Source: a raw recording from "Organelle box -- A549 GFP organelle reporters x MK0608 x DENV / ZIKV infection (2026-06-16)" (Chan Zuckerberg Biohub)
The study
Live A549 human lung adenocarcinoma cells, each well with one GFP organelle marker and one mCherry virus reporter, are filmed with or without virus (DENV or ZIKV), in DMSO vehicle or the antiviral MK-0608, which blocks viral genome replication.

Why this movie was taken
It is one of 16 fields of well C2, dengue virus with DMSO; companion wells are uninfected and/or given MK-0608 (30 µM). Nobody chose it for what it shows. Top left: GFP-TOMM20, mitochondrial outer membrane. Top right: label-free phase, one plane. Bottom left: mCherry pAL40, a dengue infection sensor; by general knowledge, not the record, such sensors are anchored in the endoplasmic reticulum and designed to move into the nucleus once cut by viral protease. Bottom right: merge, GFP green, mCherry magenta. Spinning-disk confocal; 0.353 µm per pixel. There are 4 frames, at 0, 6, 12 and 18 h after the first; filming began a few hours after virus was added, dose not given. GFP is a maximum projection that may not span the whole cell depth. Gamma is 0.7, contrast is fixed and the brightest parts can saturate; bleaching, drift and focus are uncorrected. Cells can move, divide or detach unseen between frames.

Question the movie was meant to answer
Do the sensor's location, the mitochondria and the cells change over 18 h in this virus-exposed, vehicle-treated well, and if so how and when?

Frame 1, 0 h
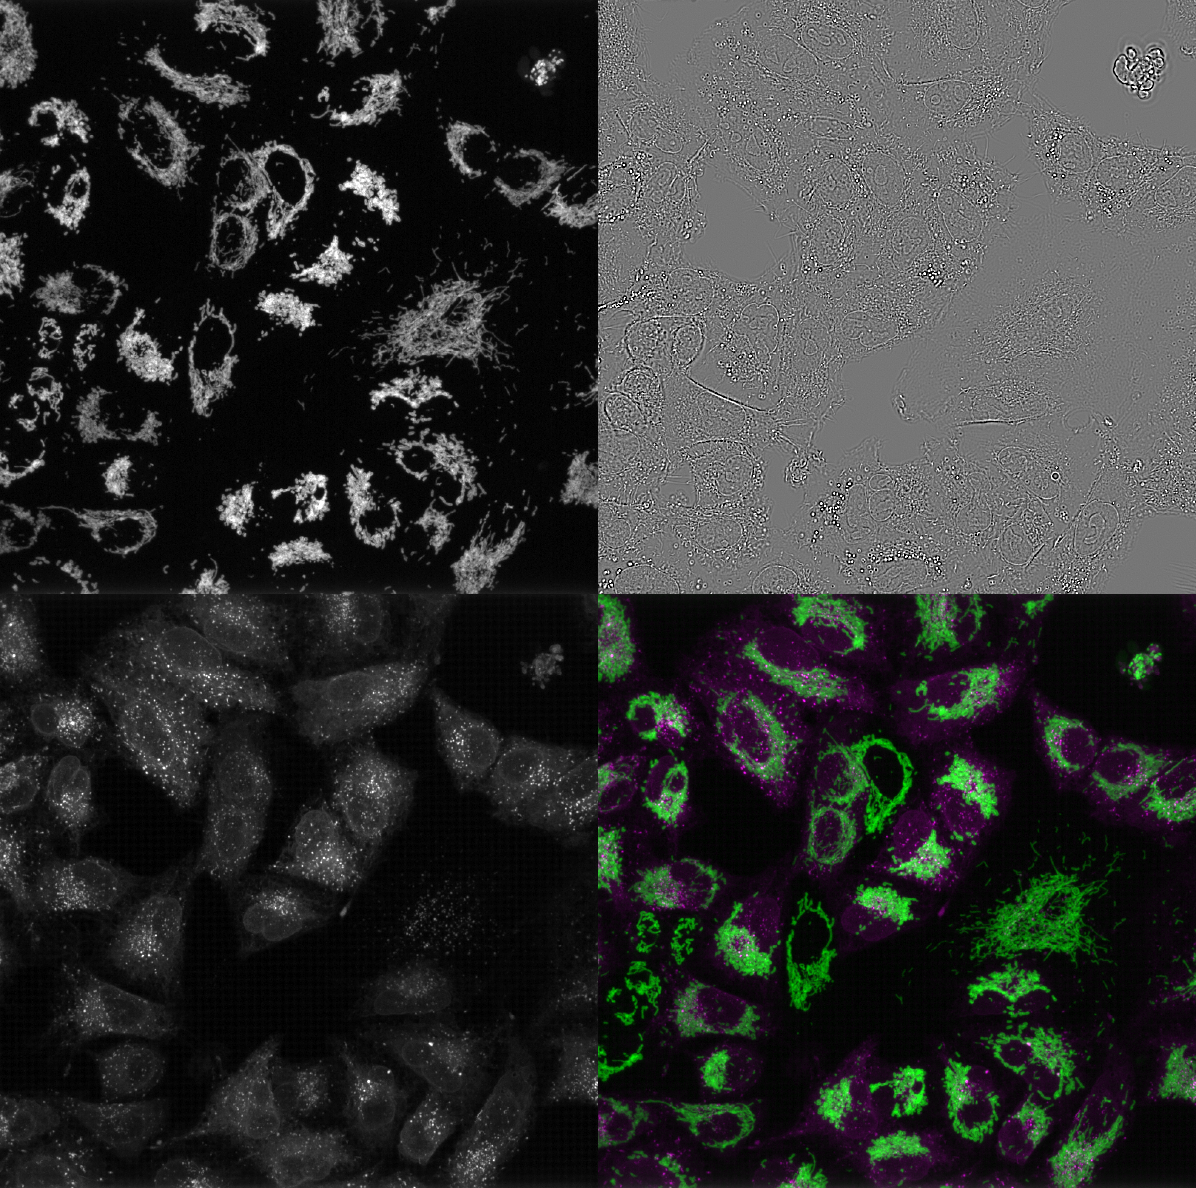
These are A549 lung epithelial cells that dengue virus can turn into replication factories. The virus translates its polyprotein on the ER and remodels ER membrane to copy its RNA, while its NS2B-NS3 protease cuts viral and some host proteins. The pAL40 sensor exploits that protease: uncut, it should stay on ER membrane, and once cut, its mCherry should enter the nucleus. GFP-TOMM20 outlines mitochondria, whose shape reflects fusion, fission and transport along microtubules. In other work dengue alters this balance, with both elongation (PMC8540793) and impaired fusion through mitofusin cleavage (PMC4696832) reported. With only DMSO present, nothing here restrains replication.

Most cells are spread and attached, and the sensor is mainly cytoplasmic, with a diffuse haze and many puncta (perhaps lysosomes or aggregates). Nuclei are outlined but do not stand out as strongly filled, so there is no clear sign of widespread cleavage yet. A few nuclei are already lobed. Sensor level varies, and a few cells carry little, so they could be infected without reporting it.

Mitochondria already differ between cells: one broad, flat cell has long, radiating filaments, while many others hold short, thick pieces packed beside the nucleus. With virus already present, this cannot be called an uninfected baseline. Two side-by-side pairs of rounded, sensor-poor cells with small broken rings of mitochondria have probably just divided, so the population is still cycling. One shrunken, blebbed cell is probably dead, from an unknown cause.

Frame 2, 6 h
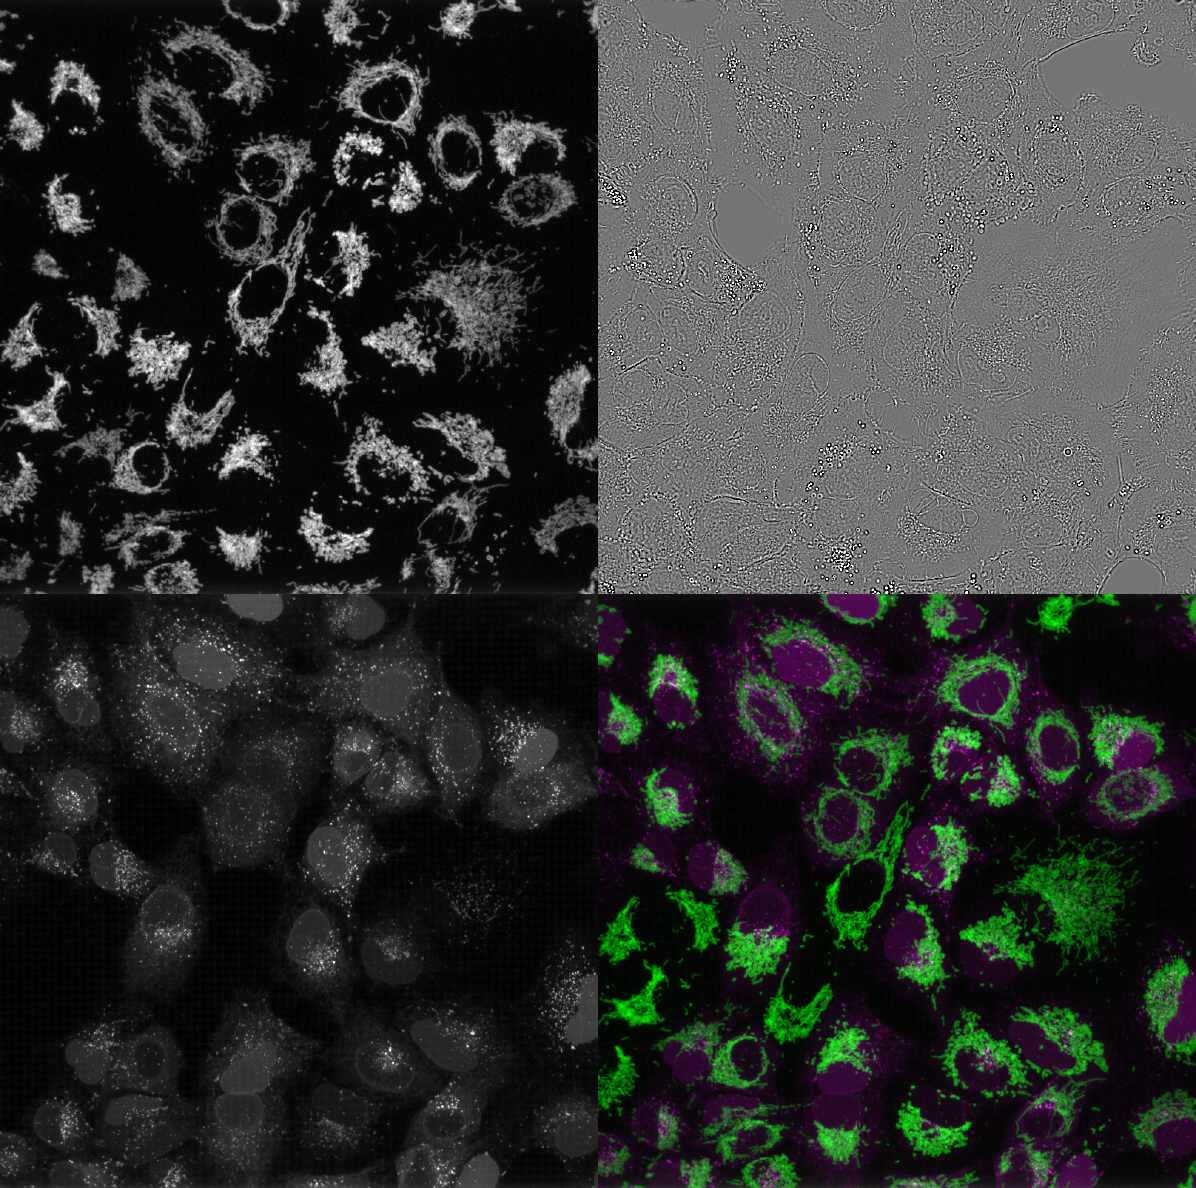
Dengue protease has probably become active in many of these cells. At 0 h the nuclei were mostly outlined, but by 6 h many are evenly filled with mCherry and brighter than the surrounding cytoplasm, as expected if NS2B-NS3 frees the sensor from the ER and it is imported. That implies the viral polyprotein is being translated. Division could also redistribute the sensor, but so many smooth, intact interphase nuclei make it an unlikely main cause. Cells are not in step: some nuclei remain dark or only outlined, suggesting later infection, less protease or no infection. Puncta persist, so that pool is apparently not released.

Mitochondria show no matching uniform switch. Some cells with filled nuclei keep filamentous networks around the nucleus, while others hold short pieces in a crescent beside it, a form already common at 0 h. The broad, sensor-poor cell keeps its long filaments, but its infection state is unreadable. Most cells remain spread, so cleavage precedes any widespread cell loss.

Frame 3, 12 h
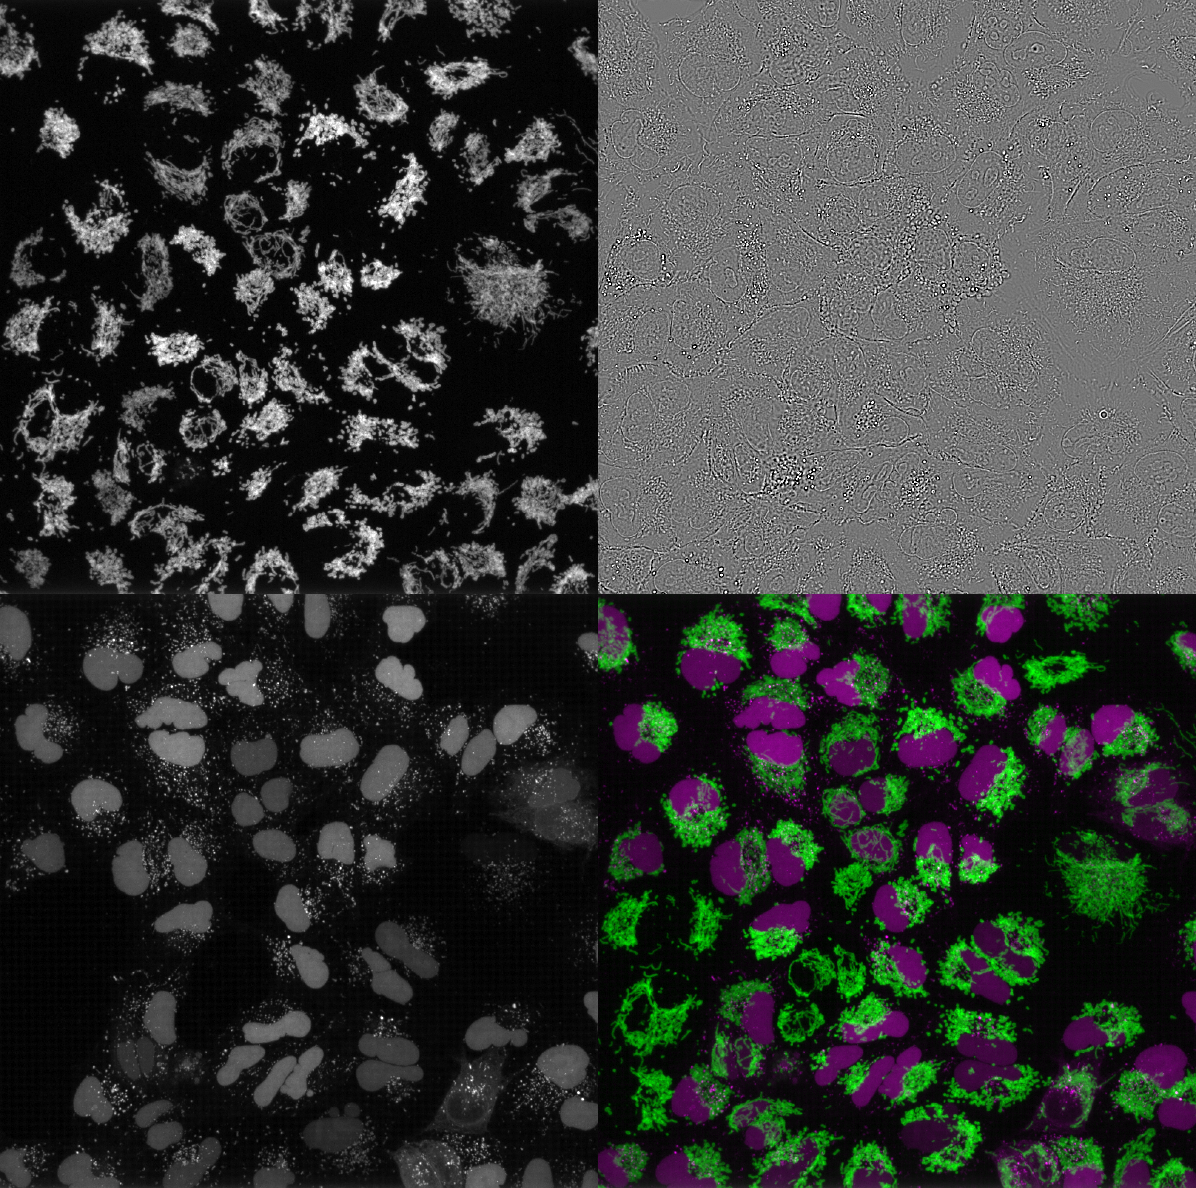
Protease activity now seems to have spread through most sensor-expressing cells. Their nuclei are strongly filled while the cytoplasmic haze that persisted at 6 h has largely drained, as expected if NS2B-NS3 has cut most of the releasable ER pool. Puncta remain outside the nucleus. Even the broad, sensor-poor cell now has a faint but evenly filled nucleus, so it probably contains active protease too and is dim because it makes little sensor. A few cells near the edges still hold cytoplasmic sensor: in some the nucleus is darker, so infection is late or absent, and in one adjoining pair it has begun to brighten.

Many filled nuclei are bean-shaped, notched or lobed, with mitochondria packed into the concave side. Some nuclei were lobed at 0 h, but the filling now makes the shape easy to see. In other work flaviviruses pull ER and cytoskeleton in around the nucleus (PMC10754076, PMC10766649), which could dent it; neither is labelled here, and crowding is an alternative.

Mitochondria show no clear shift across the population. Short clusters and crescents are common, as they were at 0 h; some cells with filled nuclei keep filaments wrapped around them, and some sensor-poor cells have compact clumps. Cleavage is therefore not followed by prompt fragmentation in every cell.

The field holds more, smaller cells, several with paired nuclei, suggesting division, or cells moving in. Widespread loss is still absent.

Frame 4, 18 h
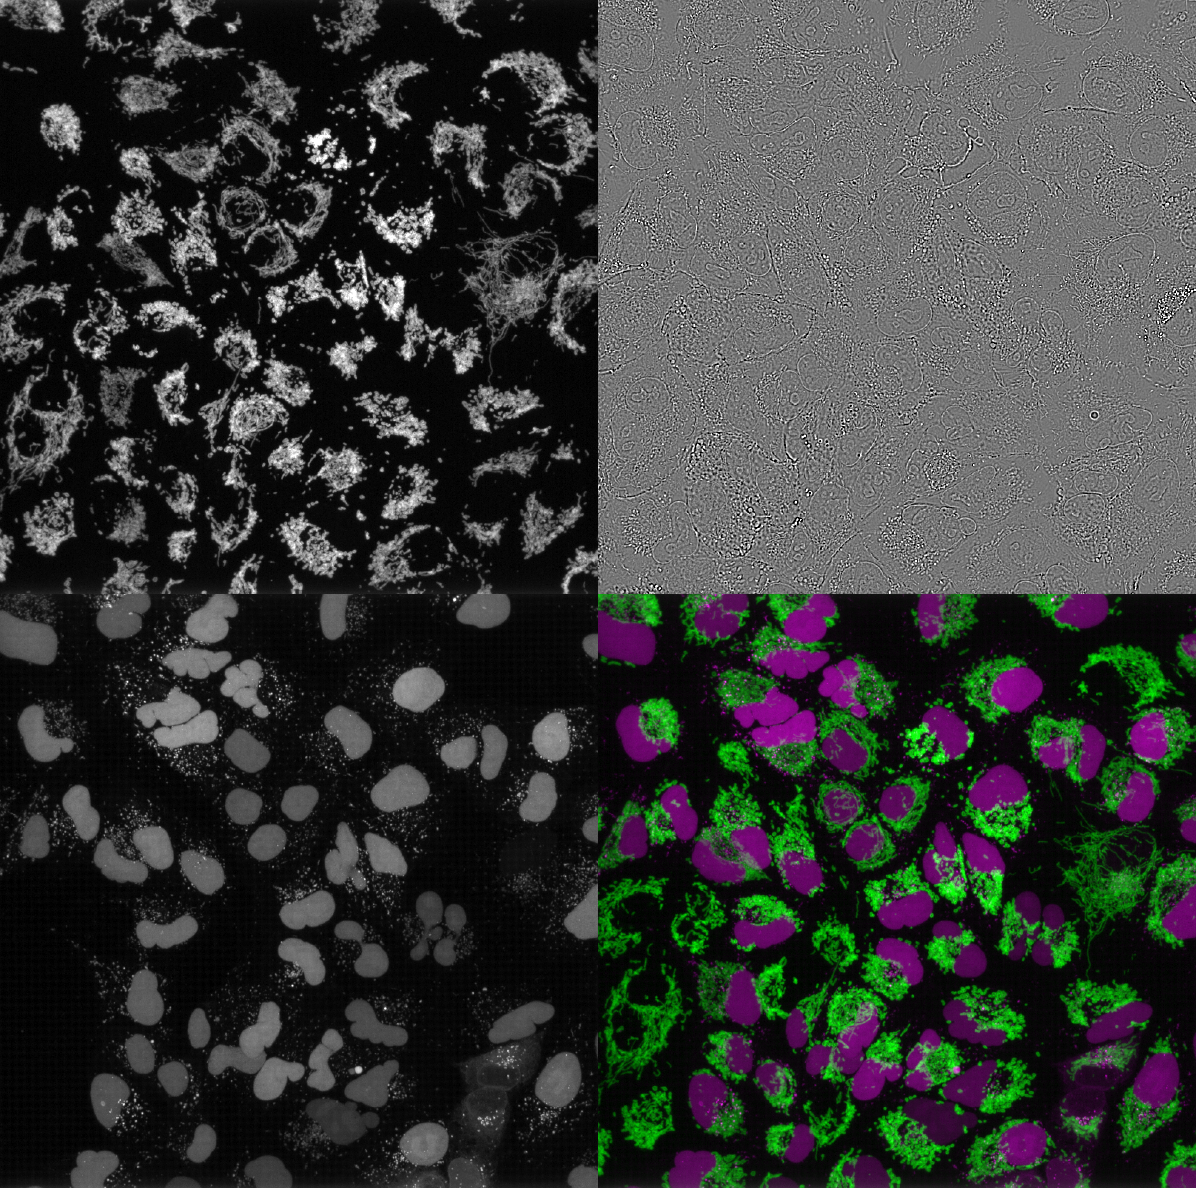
Sensor cleavage is close to a plateau in the number of cells showing it, although cut mCherry still builds up. Most sensor-expressing nuclei were already filled at 12 h and remain so, now somewhat brighter (median up by roughly 15%), with little cytoplasmic haze left and puncta still outside. Two adjoining cells near one edge hold sensor around darker nuclei, so protease activity is low or absent there, and infection is not uniform. Beside them, cut off by the edge, another cell keeps haze around an outlined nucleus.

Mitochondria still do not follow the sensor in any uniform way. Some cells with filled nuclei carry round, separate beads, and one holds bright, swollen clumps beside a sharply contrasted, blebbed cell edge, probably from stress and early retraction. Yet three neighbouring cells with filled nuclei keep fine filaments, and the broad cell, whose nucleus remains faintly filled, has opened its compact network into longer strands. Active protease is thus compatible with elongated mitochondria, and beading looks like a response of individual cells, perhaps set by viral load or energy stress, with no population-wide step.

Several nuclei are deeply lobed, and one is now split into smooth lobes with mitochondria between them. A dumbbell-shaped nucleus of similar dimness lay nearby at 12 h and may be its earlier form, which would favour progressive constriction; faulty division or early death could also explain it. Most cells remain attached, so extensive protease activity has not yet brought widespread cell loss.

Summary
Dengue virus translates its polyprotein on the ER, where its NS2B-NS3 protease can cut the anchored sensor and let mCherry enter the nucleus. At 0 h the sensor was mainly cytoplasmic and nuclei were mostly only outlined. By 6 h many nuclei were evenly filled while cytoplasmic haze remained, so protease was probably already active, though not in step between cells. By 12 h most sensor-expressing nuclei were strongly filled and the haze had largely drained. By 18 h few further cells had switched, but filled nuclei were still brightening; an adjoining pair and at least one more cell at the edge kept cytoplasmic sensor. Puncta stayed outside nuclei throughout. A similar ER-anchored reporter in U2OS cells began to move about 8 h after dengue infection and was half-way at about 14 h (PMC9640912).

Mitochondria did not change as a population. Filaments, crescents and compact clumps coexisted from 0 h, and at 18 h beads and one set of swollen clumps sat alongside cells with fine filaments. Lobed nuclei were present at 0 h and conspicuous at 12 and 18 h. The cells became more numerous and crowded, and most stayed attached, so any killing was limited to isolated cells through 18 h.

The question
The movie answers it clearly for the sensor: relocation is under way at 6 h, widespread at 12 h and nearly complete in cell number at 18 h. Uninfected fields, with DMSO or MK-0608, keep the sensor cytoplasmic through 18 h, so relocation depends on virus. In one dengue field with MK-0608 it is delayed but not prevented: far fewer nuclei are filled at 6 h, but most are by 18 h. Protease made from incoming genomes, or incomplete block of replication, could explain that.

For mitochondria the answer is no clear population change. Uninfected cells show the same crescents, clumps and filaments, so those forms cannot be credited to virus; only individual cells, such as the one with swollen clumps, look stressed. Cells grow denser, but uninfected fields do too. Deep nuclear lobing is striking here but milder in another field of this same well and in the MK-0608 dengue field, so its link to virus is unsettled. Six-hour gaps hide the exact onset and order in each cell.

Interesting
First, cells with dim filled nuclei can keep filamentous mitochondria: a small central group with round nuclei at 12 and 18 h, and the broad cell, whose very faint nuclear fill shows that sensor-poor cells are not necessarily uninfected. Low viral load might spare the mitochondria, though low sensor expression could also explain the dimness. The pattern is visible; the link is a guess. Staining double-stranded RNA and NS3 in tracked cells would test it.

Second, many filled nuclei have mitochondria in their notches, and one at 18 h is split into lobes. Replication membranes or cytoskeleton may press on the nucleus, but this field is also crowded. I am confident of the shape, not the cause. Imaging SEC61B, vimentin and microtubules, with density-matched uninfected controls carrying a separate nuclear label, would separate these.

Third, rounded cell pairs at 0 h, paired filled nuclei later and rising cell number suggest that cells keep dividing in the presence of virus. The uncut pair at 18 h could be sisters, since one similar cell sat nearby at 12 h, though other uncut cells lay close too. Moderately likely for division, speculative for the pair; imaging every 10 to 15 minutes with lineage tracking would decide.

